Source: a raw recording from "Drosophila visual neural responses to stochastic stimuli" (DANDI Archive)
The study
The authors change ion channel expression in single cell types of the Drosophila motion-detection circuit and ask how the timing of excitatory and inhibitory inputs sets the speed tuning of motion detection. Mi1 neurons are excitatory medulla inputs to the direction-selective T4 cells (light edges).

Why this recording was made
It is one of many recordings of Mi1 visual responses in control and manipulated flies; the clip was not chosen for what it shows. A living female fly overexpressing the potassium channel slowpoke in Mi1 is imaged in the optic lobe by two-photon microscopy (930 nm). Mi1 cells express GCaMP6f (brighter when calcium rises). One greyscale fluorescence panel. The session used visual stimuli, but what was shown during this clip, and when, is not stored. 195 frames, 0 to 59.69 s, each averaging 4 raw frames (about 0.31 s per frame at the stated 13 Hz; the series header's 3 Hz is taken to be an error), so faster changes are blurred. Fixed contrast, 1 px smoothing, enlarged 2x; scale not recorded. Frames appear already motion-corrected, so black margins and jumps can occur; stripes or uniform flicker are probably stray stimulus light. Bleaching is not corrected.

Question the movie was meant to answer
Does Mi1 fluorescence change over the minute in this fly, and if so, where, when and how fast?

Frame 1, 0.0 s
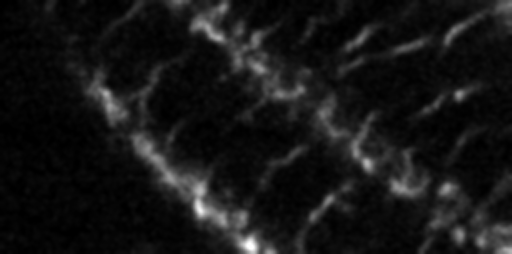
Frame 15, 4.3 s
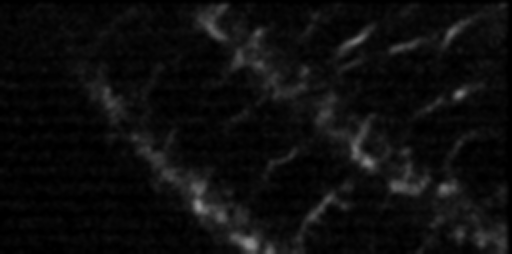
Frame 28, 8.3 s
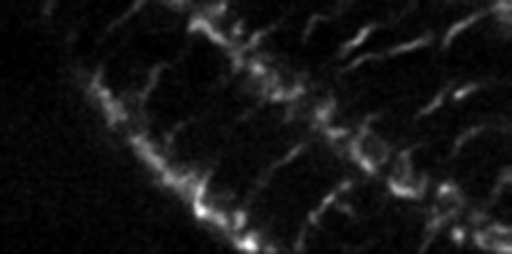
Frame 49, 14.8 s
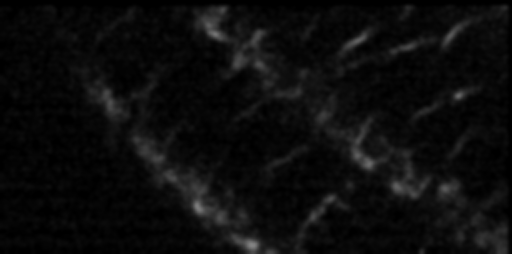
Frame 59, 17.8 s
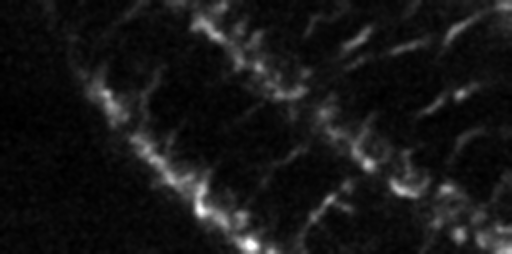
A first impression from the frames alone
Mi1 calcium is high between striped epochs and suppressed during them, in six cycles about 10 s apart. Seen: GCaMP6f holds two states of about 5 s each. Falls begin near 2.5, 12.6, 22.7, 32.7, 42.8 and 52.6 s, and rises near 7.4, 17.3, 27.4, 37.4, 47.4 and 57.5 s. Faint striping appears shortly before or as each fall begins and fades around each rise. Established: Mi1 is an ON cell relieved of L1's glutamatergic inhibition by light. Inference: if the stripes are stimulus light, an ON neuron loses about two-thirds of its signal while the pattern plays and recovers when it stops. That would fit a tonically depolarised Mi1 on a bright or grey background that is suppressed by a darker mean, by surround inhibition or by contrast-driven inhibition. The earlier notes report the same opposite phase in one control fly, so overexpressed slowpoke is not required.

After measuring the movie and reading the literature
Mi1 brightens during flicker, dims on steady light
The repeated bright periods in these fly motion-circuit neurons are real, but stray light in the pictures indicates that they occur while an irregular flicker plays and that the striped dim periods are steady pauses, so this looks like an ordinary response to a stimulus and not suppression by one.

Limits first: no stimulus log, raw-rate frames or luminance-matched control is available, so what is seen is a timing relation between calcium and stray light; the mechanism is untested.

Mi1 is an ON neuron, excited when light increases (established; PMC6079023). In this fly its calcium alternates between two levels about every 10 s. All 10 measurable transitions fall into the striped epochs and rise out of them, by about three-fold. Every pixel of the cell mask takes part, and shifts and saturation are too small to matter. The first reader's observation stands.

The explanation probably has the stimulus the wrong way round. In cell-free tissue, striped epochs hold one narrow ripple, near 14 cycles per frame, which is close to 180 Hz and fits a display refreshing at a fixed level (inference). In unstriped epochs the ripple is truly gone, since adding one back restores the power. Broad irregular bands replace it. They cross the width of the image, agreeing between left and right of the same frame (0.79) but not of mismatched frames. Background flicker is larger in 5 of 5 unstriped than in 6 of 6 striped epochs, even after cell-correlated fluctuation is removed. These are signs of random flicker alternating with a steady field, and the dataset is titled responses to stochastic stimuli.

Across the main movie, three more slowpoke movies and one control, 52 of 53 transitions follow the rule (5 movies, 4 flies). The control shows that slowpoke is not required, in one fly. The simplest reading is that flicker raises the mean of a rectifying ON response.

Against this: the background mean is 12% higher in the high phase here and 24% in the control, so a brighter mean is not excluded there, although three movies with ratios of 0.96 to 1.02 show the same modulation. In movie 332 flicker measures overlap slightly. Fine-scale light-to-cell correlation is weak. Most importantly, the GluCl RNAi fly sees flicker in three epochs but Mi1 does not rise (1 of 6 transitions). One drifting clip cannot decide whether that is biology.

Averaging four raw frames blurs fast responses and weakens stripes, but it is the same in both states and cannot create the 10 s alternation. The excerpt was not chosen for it, and motion correction cannot either.

The source paper and the study of contrast adaptation in Mi1 could not be opened. The nearest opened paper images Mi1 under noise with grey interleaves as baseline (PMC13211874). What remains is a count of an expected response, of practical use because stray light can serve as a stimulus clock.

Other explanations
1. The pattern plays in the striped epochs and suppresses Mi1 (first reader): about 4%. For: low calcium coincides with stripes. Against: stripes are one steady frequency with low variance; irregular light is in the other epochs. A fast regular pattern in the striped epochs cannot be wholly excluded without a log.
2. Striped epoch is a dark screen: about 3%. Against: background in stripes is about that of the flicker phase (ratios 0.96 to 1.24), and the GluCl RNAi movie has an early dim, unstriped segment with lower background (1.6-2.4 against 4-4.5).
3. Brighter mean light in the high phase, not contrast: about 15%. For: main 1.12 and control 1.24. Against: 0.96 to 1.02 in three movies with the same Mi1 modulation; scattered Mi1 fluorescence would also lift the background.
4. Stripes present in both but masked: under 2% (injection test).
5. Motion, focus, bleaching or saturation: under 2% for the alternation; it reverses ten times in step with the light.
6. Spontaneous oscillation: under 1%.

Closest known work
Nearest opened: PMC13211874. Same: Mi1, GCaMP6f, two-photon; transient then sustained plateau to full-field light; 20 Hz ternary noise, with baseline fluorescence from grey interleaves. Differs: no slowpoke, and the passages read do not report a raised mean during noise. Left as new: only that raised mean, counted here in 4 flies.
PMC11450186 (opened): intermediate brightness before white noise to capture baseline; Tm1/Tm9, not Mi1.
PMC8967382 (opened): cites Matulis et al. 2020 for strong, nearly instantaneous contrast adaptation in Mi1; does not image Mi1 in the passages read.
PMC7003801 (Matulis et al. 2020; not available): lead only; may already contain this.
PMC5737883 (opened): cites a Mi1 DC component of 10-20% of the transient peak; no noise-evoked mean.
PMC6079023 (opened): Mi1 depolarises to light increments and L1 activation lowers its calcium; no flicker.
PMC7485980 (opened): GCaMP6f flash responses in L2; a different cell.

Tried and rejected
Row SD did not separate the states, since irregular bands raise it too; narrowband power did. Cross-correlation of stray light with cell signal as an ON-sign test was weak (main, high phase: at most 0.11 at any lag), and lag 0 may be leaked light. Tile synchrony is the same in both states (0.61, 0.63), so full-field and local flicker were not told apart. The control's stripe contrast was only 6-fold; the first detector broke two runs and its exponential fits failed; a smoother detector gave 11 of 11 transitions. The control's left-right band agreement is also low (0.22). In 362 the response is weak in two cycles and one transition of 11 fails. Clipped-to-zero background (9% and 12.5%) is too small to hide stripes. Genotype amplitudes were not compared: contrast is set per movie.

